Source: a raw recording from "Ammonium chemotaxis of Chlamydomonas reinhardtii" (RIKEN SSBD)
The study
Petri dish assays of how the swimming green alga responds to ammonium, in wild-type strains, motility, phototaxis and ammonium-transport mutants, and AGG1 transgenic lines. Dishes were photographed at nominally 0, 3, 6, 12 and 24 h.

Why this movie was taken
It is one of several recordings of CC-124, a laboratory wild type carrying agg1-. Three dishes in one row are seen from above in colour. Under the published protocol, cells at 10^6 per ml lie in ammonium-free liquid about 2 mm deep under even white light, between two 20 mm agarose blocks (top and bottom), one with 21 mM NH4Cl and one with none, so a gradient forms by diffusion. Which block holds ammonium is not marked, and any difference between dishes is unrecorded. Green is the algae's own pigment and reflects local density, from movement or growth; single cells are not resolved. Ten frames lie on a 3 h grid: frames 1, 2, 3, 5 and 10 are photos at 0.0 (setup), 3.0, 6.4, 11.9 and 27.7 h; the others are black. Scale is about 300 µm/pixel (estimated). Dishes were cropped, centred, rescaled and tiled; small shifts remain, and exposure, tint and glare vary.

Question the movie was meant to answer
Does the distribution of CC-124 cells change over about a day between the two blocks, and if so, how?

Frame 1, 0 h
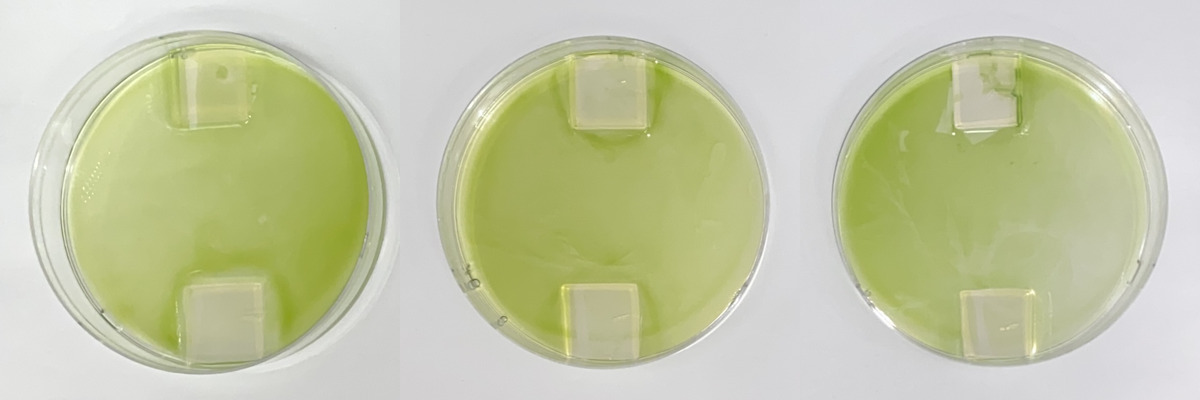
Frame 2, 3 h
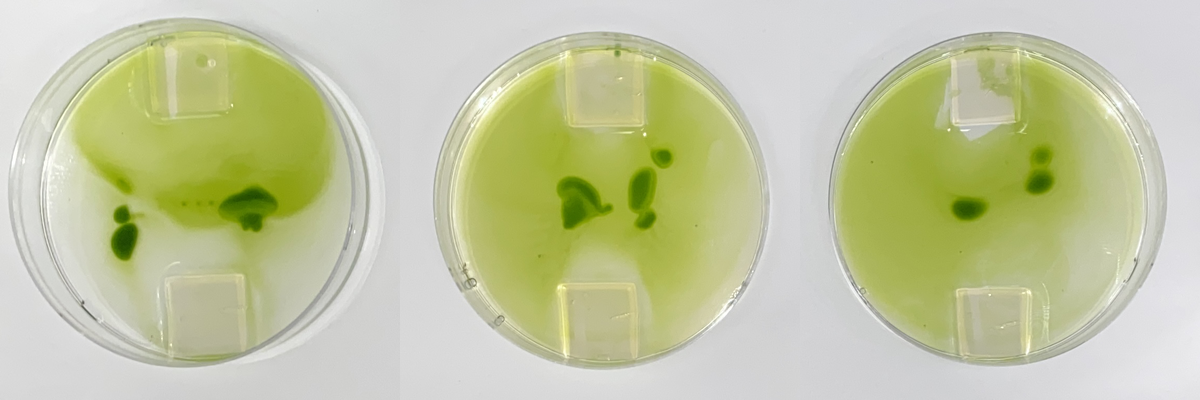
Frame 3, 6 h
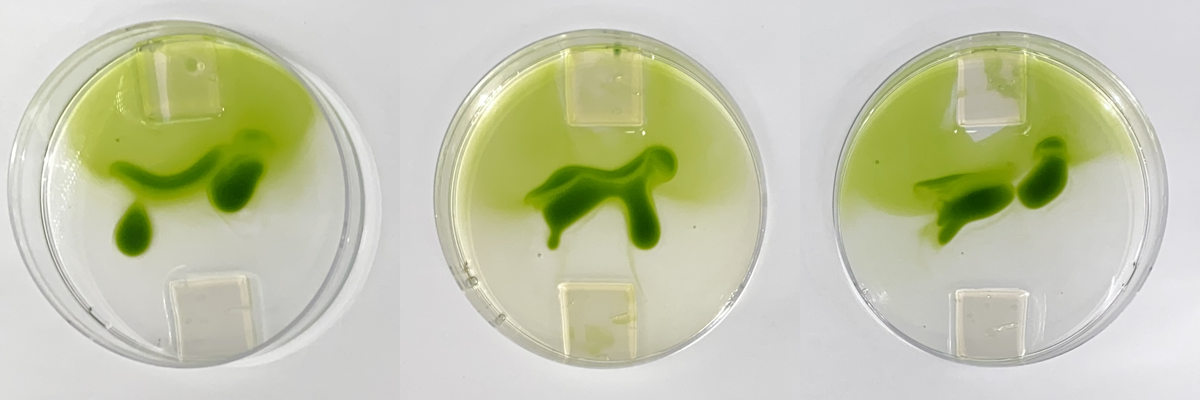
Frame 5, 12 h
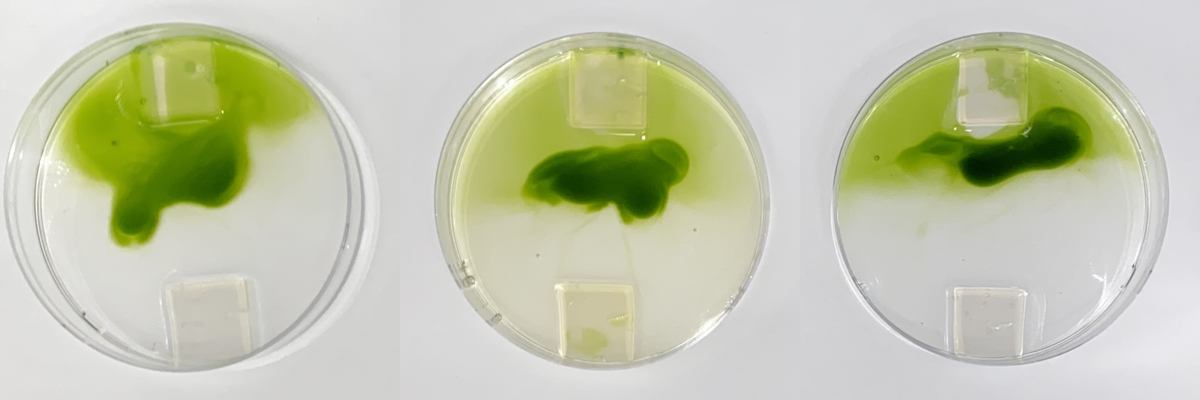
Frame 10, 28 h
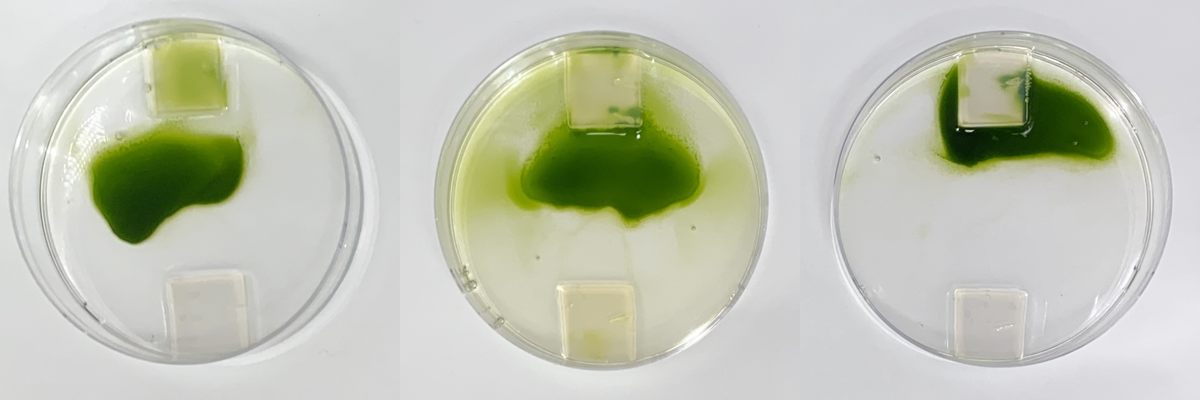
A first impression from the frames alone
The far half empties sooner than still-liquid diffusion from the upper block could signal it. Seen: the first dish's lower half is largely clear at 3 h, and all three lower halves are nearly empty at 6 h. Taking the 20 mm block as a ruler, the gap between blocks is about 4 cm and the lower rim about 6 cm from the upper block's face. Known: a small ion with a diffusion coefficient near 2e-9 m2/s has a diffusion length, sqrt(4Dt), of about 0.9 cm at 3 h and 1.3 cm at 6 h, so essentially no ammonium should be 4-6 cm away at 3 h in still liquid. Inference: the distant cells were probably moved by something else: repulsion or another signal from the lower block, a shared light bias or tilt, ammonium carried by bioconvection or handling, or swimming that wanders until cells are trapped in the crowd. Wandering alone should leave a graded profile, which fits poorly with the sharp 3 h front of the first dish. This is a stronger constraint than the notes' remark that the gradient tail could reach the patches.

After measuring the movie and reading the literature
Far half of dish empties early in one session
In all three dishes of one session, swimming algae had almost left the half of the dish far from where they ended up by about six hours, too early for ammonium to have reached that end through perfectly still water, but none of six dishes from two other sessions emptied that way and the cause was not tested.

No test here can name the cause: there is no ammonium or flow measurement, no dish with two plain blocks, and no photo between 0 and 3 h.

What is seen. By 6.4 h the far half of 3 of 3 dishes has lost most of its green: 0.17, about 0 and 0.13 of the starting value remains, somewhat more in red absorbance (up to 0.35). At 3 h only one dish is clearly depleted, and about half remains. Its front lies about 28 mm from the upper block, is about 1 cm wide, and bounds a dome that has left the side rims too. Cells gather mid-dish, where green rises.

Is it too early? In still liquid, ammonium would be 0.4 uM at the front and practically absent at 40 mm at 3 h, so the first reader's arithmetic holds. Two things weaken the step from there to 'something else moved them'. Cells wander about twenty times faster than ammonium diffuses, and a mid-dish trap would empty the far half at least as fast as dish 1. The liquid may also not be still: the authors' dye fits a spread 32 times its molecular value, which they put down to image processing, and their pH dye crossed half the dish by 3 h. That does not prove fast ammonium transport, and a density current from ammonium alone is too weak at 40 mm in my model.

What went against this reading. Wandering into a trap should leave most cells at the far rim; at 3 h the rim is thinner in 8 of 9 dishes. Dishes 2 and 3 also emptied faster than a trap allows. So directed swimming or flow is needed.

Does it repeat? No. 0 of 6 block dishes in two other sessions emptied by 5.1-6.3 h. In 3 of 3 dishes of 9_20 the near side lost more instead. A signal common to the assay should not do that, so a session factor is likely. Uneven light is the obvious suspect, but only 2 of 6 block-free dishes empty as fast, and all six pile up at the rim while cells here stop mid-dish.

Source. PMC10319813 reports gathering near the centre first, with the source at three positions, then movement to ammonium, and a highly variable index. I read the emptying as this stage, at about 50%. What remains is a timing argument not seen in the sections read. Two plain blocks, a neutral tracer and photos every few minutes would decide.

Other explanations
1. Uneven light shared by the session (about 25%). For: direction is shared within a session and differs between sessions; the paper says the assay is very sensitive to light gradients; 2 of 6 block-free dishes, presumed phototaxis controls, had emptied their far side by 6.3 h (0.11 and below 0.1), one leaving a sharp dome. Against: the other 4 keep 0.44-0.79 at 5.1-6.3 h, so light is not generally as fast. All 6 pile up at the rim, whereas here cells stop mid-dish. The paper placed the source at three positions and reports no light bias.
2. Gathering cued by the crowd and not by ammonium (about 15%). For: in the paper central collection comes first wherever the source lies; the far end thins before still ammonium could arrive. Against: no direct evidence; dish 3 keeps its far cells at 3 h although patches exist.
3. Repulsion by, or a signal from, the plain block (about 5%). For: clear pockets or channels at that block in main dish 2 and in dish 2 of 9_24 and 9_20. Against: 9_20 dishes 1 and 3 stay green round it.
4. Sinking, death or bleaching (under 3%). Against: mid-dish green rises as the far half falls; cell number was not measured.

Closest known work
Nearest: PMC10319813 (opened). Same assay, strain and lab; reports central gathering, later migration, variable CI and faster-than-molecular dye spread. Left as new: only the comparison of emptying time with ammonium diffusion, and the rim-first thinning at 3 h, neither seen in the sections read.
PMC11621555 (opened, passages only): same lab, narrow lanes; cells decrease at the sink as the gradient forms, response peaking near 6 h; dye D fitted as 7.5e-5 cm2/s, above the 4.4e-6 quoted in 2023 though called concordant. Different geometry and strain.
PMC5471259 (opened, passages only): cell diffusivity 3.9e-4 cm2/s (4.7e-4 earlier) for Chlamydomonas; phototaxis, not ammonium.
PMC8633776 (not opened, search opening only): aggregation controlled by self-made oxygen gradients on switching to respiration; dishes here were lit, so only a lead.

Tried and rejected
Single-index reading: replaced by 3 indices and 9 ROI shifts, since glare and the last-frame baseline bias each one.
Central-gap ROI: rejected as main measure because patches and far-block reflections enter it.
Wandering into a perfect trap as the whole answer: right pace for dish 1, wrong slope at 3 h.
Ammonium density current as the whole answer: too weak at 40 mm; thermal, evaporative and handling flows were not modelled.
My earlier statement that block-free dishes clear equally fast: wrong, 2 of 6 do.
Even retreat from all rims to the centre: the near side kept or gained green by 6.4 h here.
Display and processing: crop, centring and rescaling give shifts of 10-20 px, and tint and exposure vary. These could change a small 3 h difference or a late slope, but not the loss by 6.4 h, which survives all shifts and indices. Views are single photos, with no averaging or projection, but only five times were excerpted, so the course between 0 and 3 h is unseen.

